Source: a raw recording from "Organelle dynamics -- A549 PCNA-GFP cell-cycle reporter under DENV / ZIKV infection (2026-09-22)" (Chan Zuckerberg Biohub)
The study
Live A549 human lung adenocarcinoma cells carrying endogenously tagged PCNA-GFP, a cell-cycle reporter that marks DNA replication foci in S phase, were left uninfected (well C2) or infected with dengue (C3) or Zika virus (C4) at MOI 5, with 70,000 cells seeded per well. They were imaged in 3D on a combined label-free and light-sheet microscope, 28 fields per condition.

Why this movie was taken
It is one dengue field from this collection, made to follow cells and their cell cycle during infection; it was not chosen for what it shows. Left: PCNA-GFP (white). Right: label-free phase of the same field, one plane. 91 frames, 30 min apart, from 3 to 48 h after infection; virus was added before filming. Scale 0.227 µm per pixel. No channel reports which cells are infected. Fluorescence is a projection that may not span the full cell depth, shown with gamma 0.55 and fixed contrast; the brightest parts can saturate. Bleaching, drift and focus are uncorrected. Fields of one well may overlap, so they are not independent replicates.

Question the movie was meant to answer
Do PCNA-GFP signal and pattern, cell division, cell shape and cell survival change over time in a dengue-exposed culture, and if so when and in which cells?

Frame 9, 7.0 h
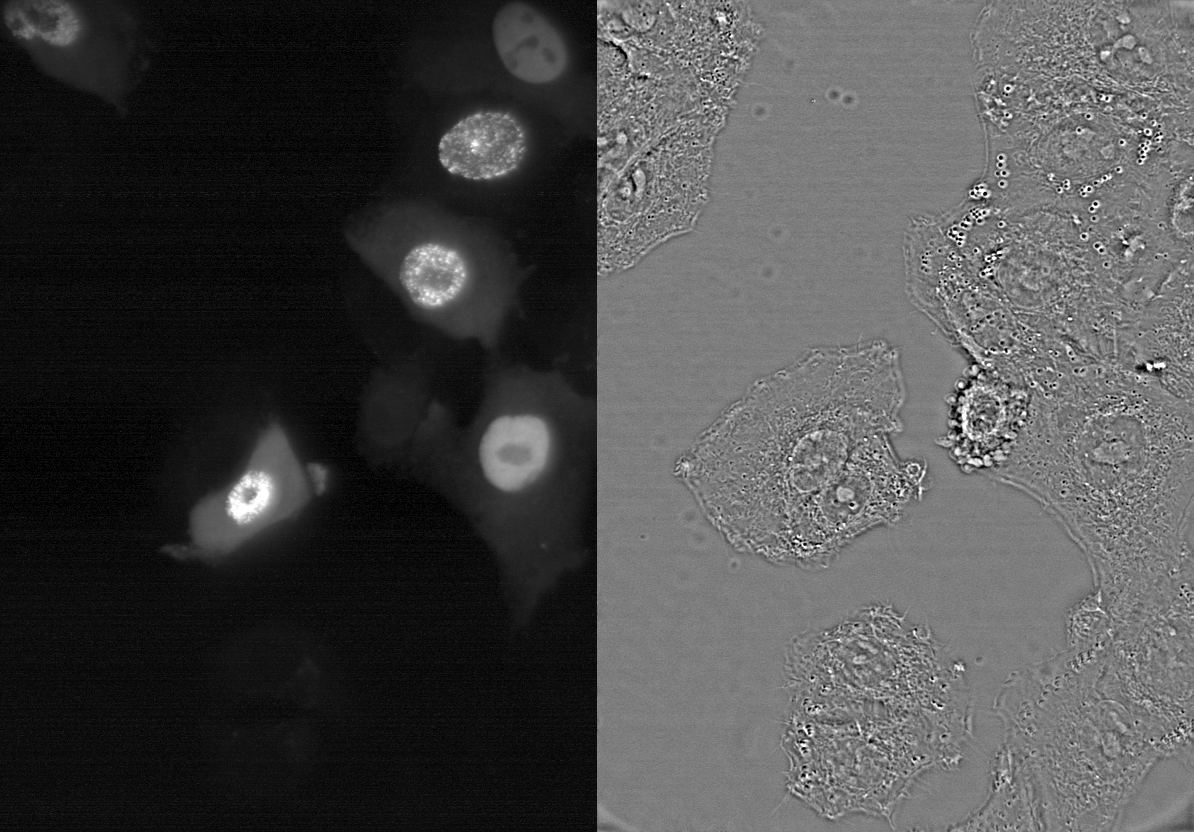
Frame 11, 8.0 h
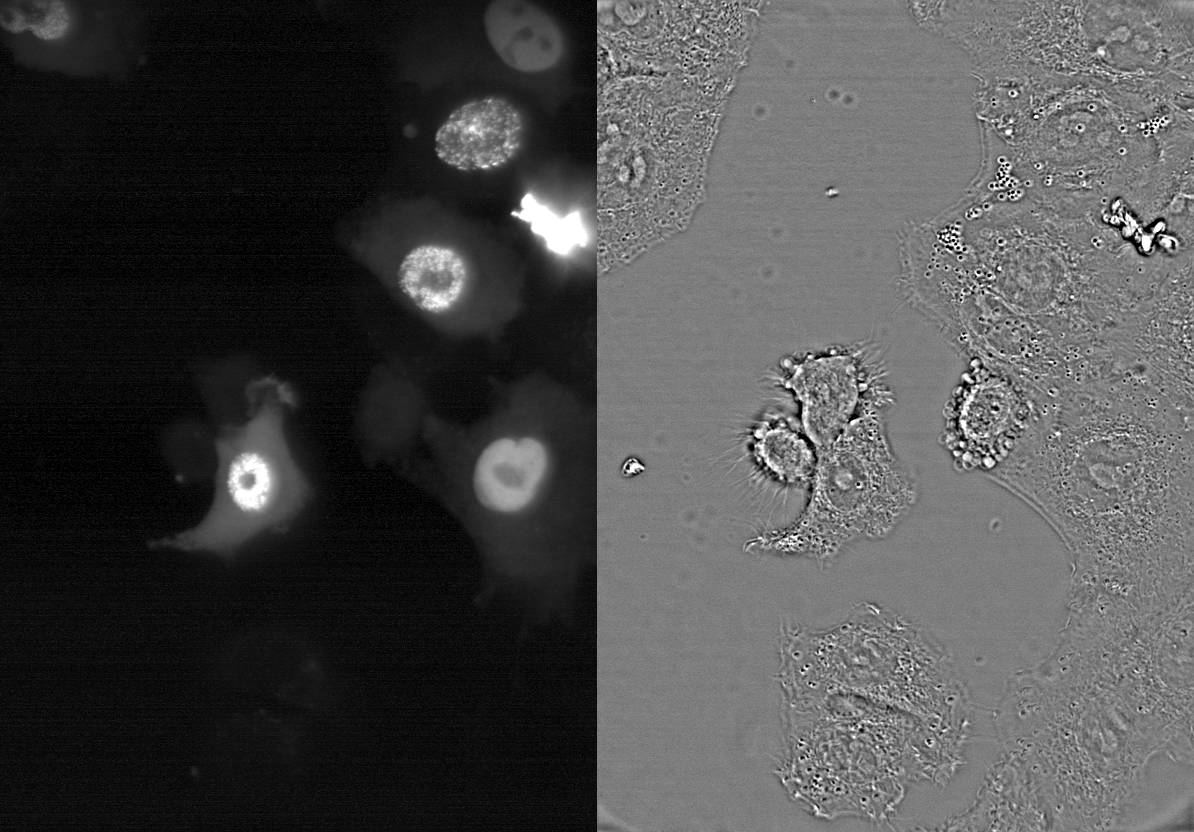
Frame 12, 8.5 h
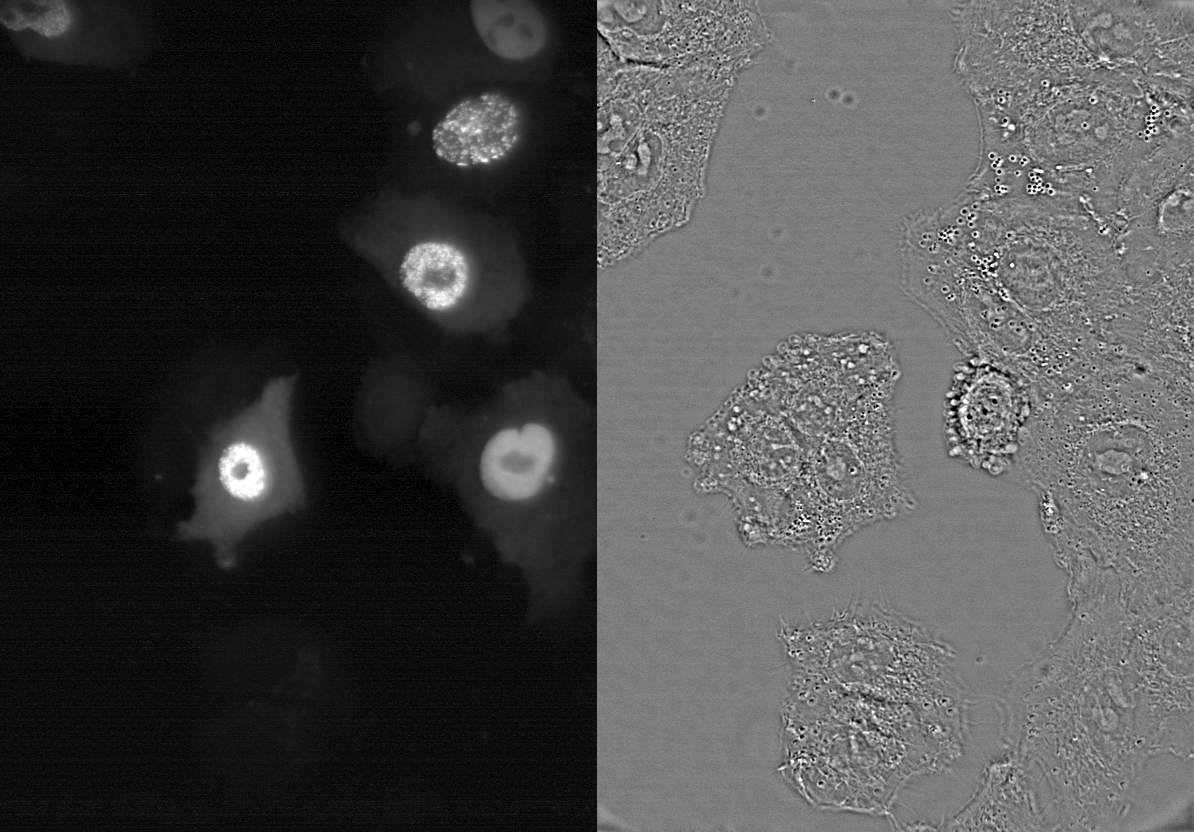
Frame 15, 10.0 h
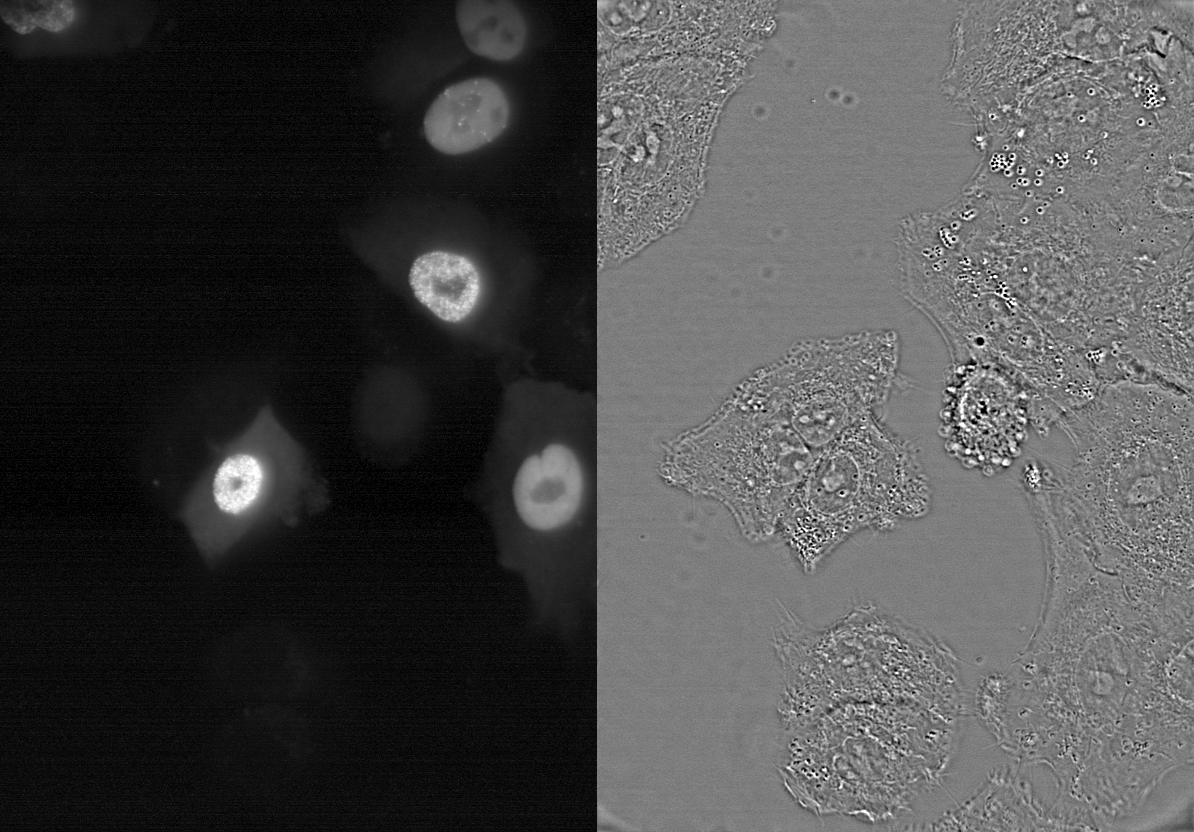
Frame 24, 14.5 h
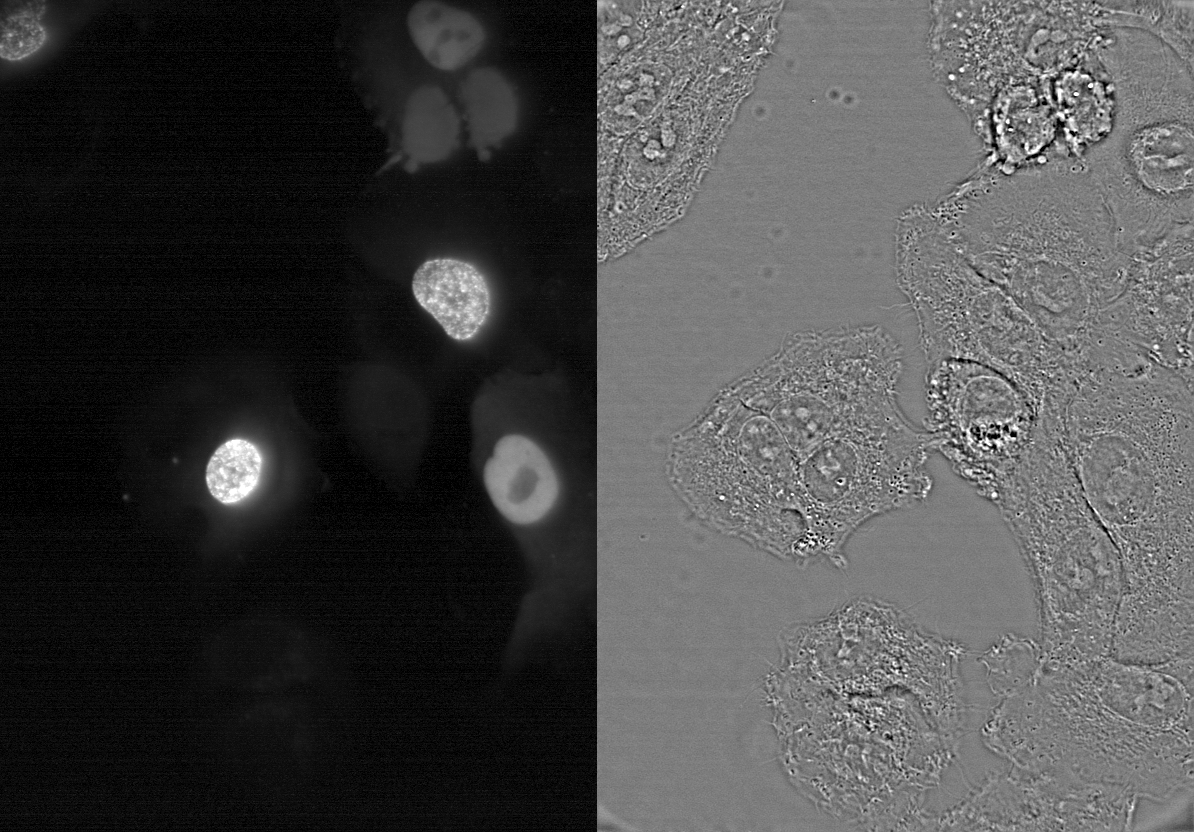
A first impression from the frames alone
Replication foci vanish for about an hour, return, and the cell then dies with foci still present. Seen: dense PCNA foci form at 6.0 h, dissolve into an almost even bright nucleus around 17.5-18.5 h, and are sharp again by 19.5 h. They persist until the cell blebs at 22.5 h. The rim stays sharp and the total signal stays high during the gap, so the clamps seem to have been released rather than lost. The notes favour fork stalling. A second reading deserves equal weight: the gap comes about 11.5-12.5 h after S entry, close to the 12 h S phase of the upper-left cell. This cell may therefore have finished S, entered a brief G2-like state and loaded clamps again, as in re-replication or endoreplication. Reloading for DNA repair is a third option.

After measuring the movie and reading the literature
DNA-copying sites switch off, then back on
In five cell nuclei from two dengue-exposed fields, the bright spots that mark DNA copying faded for one to several hours and then came back; no confirmed case turned up in three uninfected fields, but what causes it was not tested.

No marker of infection, DNA synthesis, DNA content or translation was filmed, so cause and mechanism are untested. What is seen is narrower: PCNA foci disappear and return.

A replicating nucleus carries PCNA in foci and turns even when synthesis ends. In the cell flagged by the first reader, focus contrast falls from 0.145 at 16.5 h to 0.053 at 18.0-18.5 h, its pre-S level, and is 0.119 at 19.5 h; nuclear signal dips only about 14%. It blebs at 22.5 h. A second cell in the field does nearly the same at 20.5-22.0 h, though some central foci persist and its nucleus leaks when foci return. In one of two further dengue fields, three nuclei lose and regain foci; there only one loss is measured and the returns are by eye. That makes five nuclei, perhaps four independent events, in 2 of 3 dengue fields. Most do not do this: others finish S normally, including one exiting at 17.5 h.

Could the display or projection produce it? Asynchrony between neighbours, an unchanged non-S nucleus, near-constant signal and no saturation in the gap argue against. A softer edge and smaller nuclear area in the gap leave a small depth change possible; raw z-stacks were unavailable.

Three uninfected fields gave no confirmed gap in 42 S tracks. This zero is soft: many tracks are partial, the tracker misses lobed nuclei (it did not recover those in C_3_0017), whole-field viewing was three-hourly while gaps last about 1.5-2 h, and one shallow dip was not checked frame by frame. With one well per condition, infection cannot be separated from a well effect. Lasting loss of foci without division also occurs in a control nucleus, so it is not evidence.

I favour an interruption within S. Gaps begin about 9.5-13.5 h after S entry, against 13-19 h S phases in 11 control tracks, and the returning foci resemble mid-S. But one dengue cell finished S in about 12 h, late-S contrast overlaps (8 of 26 control exits below 0.19), and all five nuclei entered S at 6-11 h, so clock time and S age are confounded. Re-replication, or repair loading before death (four of five die soon), remain open.

Nearest opened paper: stress signalling or translation block reversibly slows forks within an hour, without virus (PMC7366693). Dengue 4 triggers that signalling in A549 after 12 h, yet another study finds flavivirus shutoff uncoupled from it. The link is inference. No paper accompanies the record, and limited searches found no such gap and return in RNA-virus infection (25-27, 31, 39).

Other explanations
(1) S finished, short G2-like state, then re-replication: 20%. For: S age at the gap (about 9.5-13.5 h) overlaps the 12 h S phase of one dengue cell and, for cell 2, the shortest control S phases. All five nuclei entered S at 6-11 h, so time since infection (17-20.5 h) and S age cannot be separated. Against: pattern and S length above. Test: DNA content, not available.
(2) Reloading is repair or a pre-death event: 15%, possibly for the second phase only. For: four of five nuclei die within about 0.5-5 h of reloading. Against: the lower lobed nucleus lasts about 12 h or more.
(3) Checkpoint-type fork stalling, the note's favourite: 10% as sole cause; forks that stall with clamps retained would keep foci. PMC4191428 (abstract only) reports more PCNA foci under replication stress. Not tested.
(4) Depth, projection or focus: 5%. See report; z-stack not available.
(5) Light damage or a well effect: not separable from infection, since there is one well per condition.

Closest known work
Nearest opened: PMC7366693 (passages). Stress-response activation or cycloheximide cuts fork progression within 1 h in U2OS, restorable with inhibitors; only speculates about viruses. Same: fast, reversible loss of replication. Differs: drugs, fibre/EdU assays, no infection, no live PCNA. Left as new: gap and return of PCNA foci in individual dengue-exposed cells.
PMC10653888 (opened, passages): A549, p-eIF2a after 12 h, peak 24 h, PKR-dependent; translation arrest with DENV4 but not Zika. Differs: no DNA replication, no live single cells; serotype of the present virus unknown.
PMC5225315 (opened, passages): flaviviruses repress translation, uncoupled from stress responses; cites few sporadically oscillating stress granules in dengue-infected Huh7, but itself detected none. That counts against a stress-granule-like pulse.
Abstracts only: PMC6914801 (ATAD5 removes PCNA from stalled forks and helps restart), PMC9093132 and PMC9606669 (Zika and DNA damage), PMC3447815 (normal live PCNA patterns). Searches 25, 26, 27, 31, 39 returned no match; limited to titles and abstracts of open papers.

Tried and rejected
Corrections to my first version. (a) I said the automatic search recovered two C_3_0017 gaps; it did not. Its two flags there are other tracks: (379,586) follows the cell that loses foci at frame 26 and then its dead fragments, and (99,10) is an uninspected edge track. The three C_3_0017 returns rest on my eye. The C_3_0180 flag (12,452) is an uninspected track near the top edge, probably dead-cell debris. (b) I gave S entry to gap as down to 7 h; a check puts it near 9.5-10 h for the lobed nuclei, which weakens the timing argument. (c) I used lasting loss in C_3_0180 and C_3_0017 as support; withdrawn, because a control nucleus in C_2_0188 (764,139) also goes even after S and does not divide by 48 h.
Control flags: C_2_0030 (393,113) is a track swap, frames show late foci, even nucleus, mitosis; C_2_0030 (679,348) appears to cross a division, judged from 3-hourly frames; C_2_0188 (702,347) shows a shallow contrast dip at frames 44-54 under the looser rule and still looks granular at frame 49, not checked frame by frame.
Trackers in checks discarded. Not done: Zika, remaining dengue fields, z-stacks.

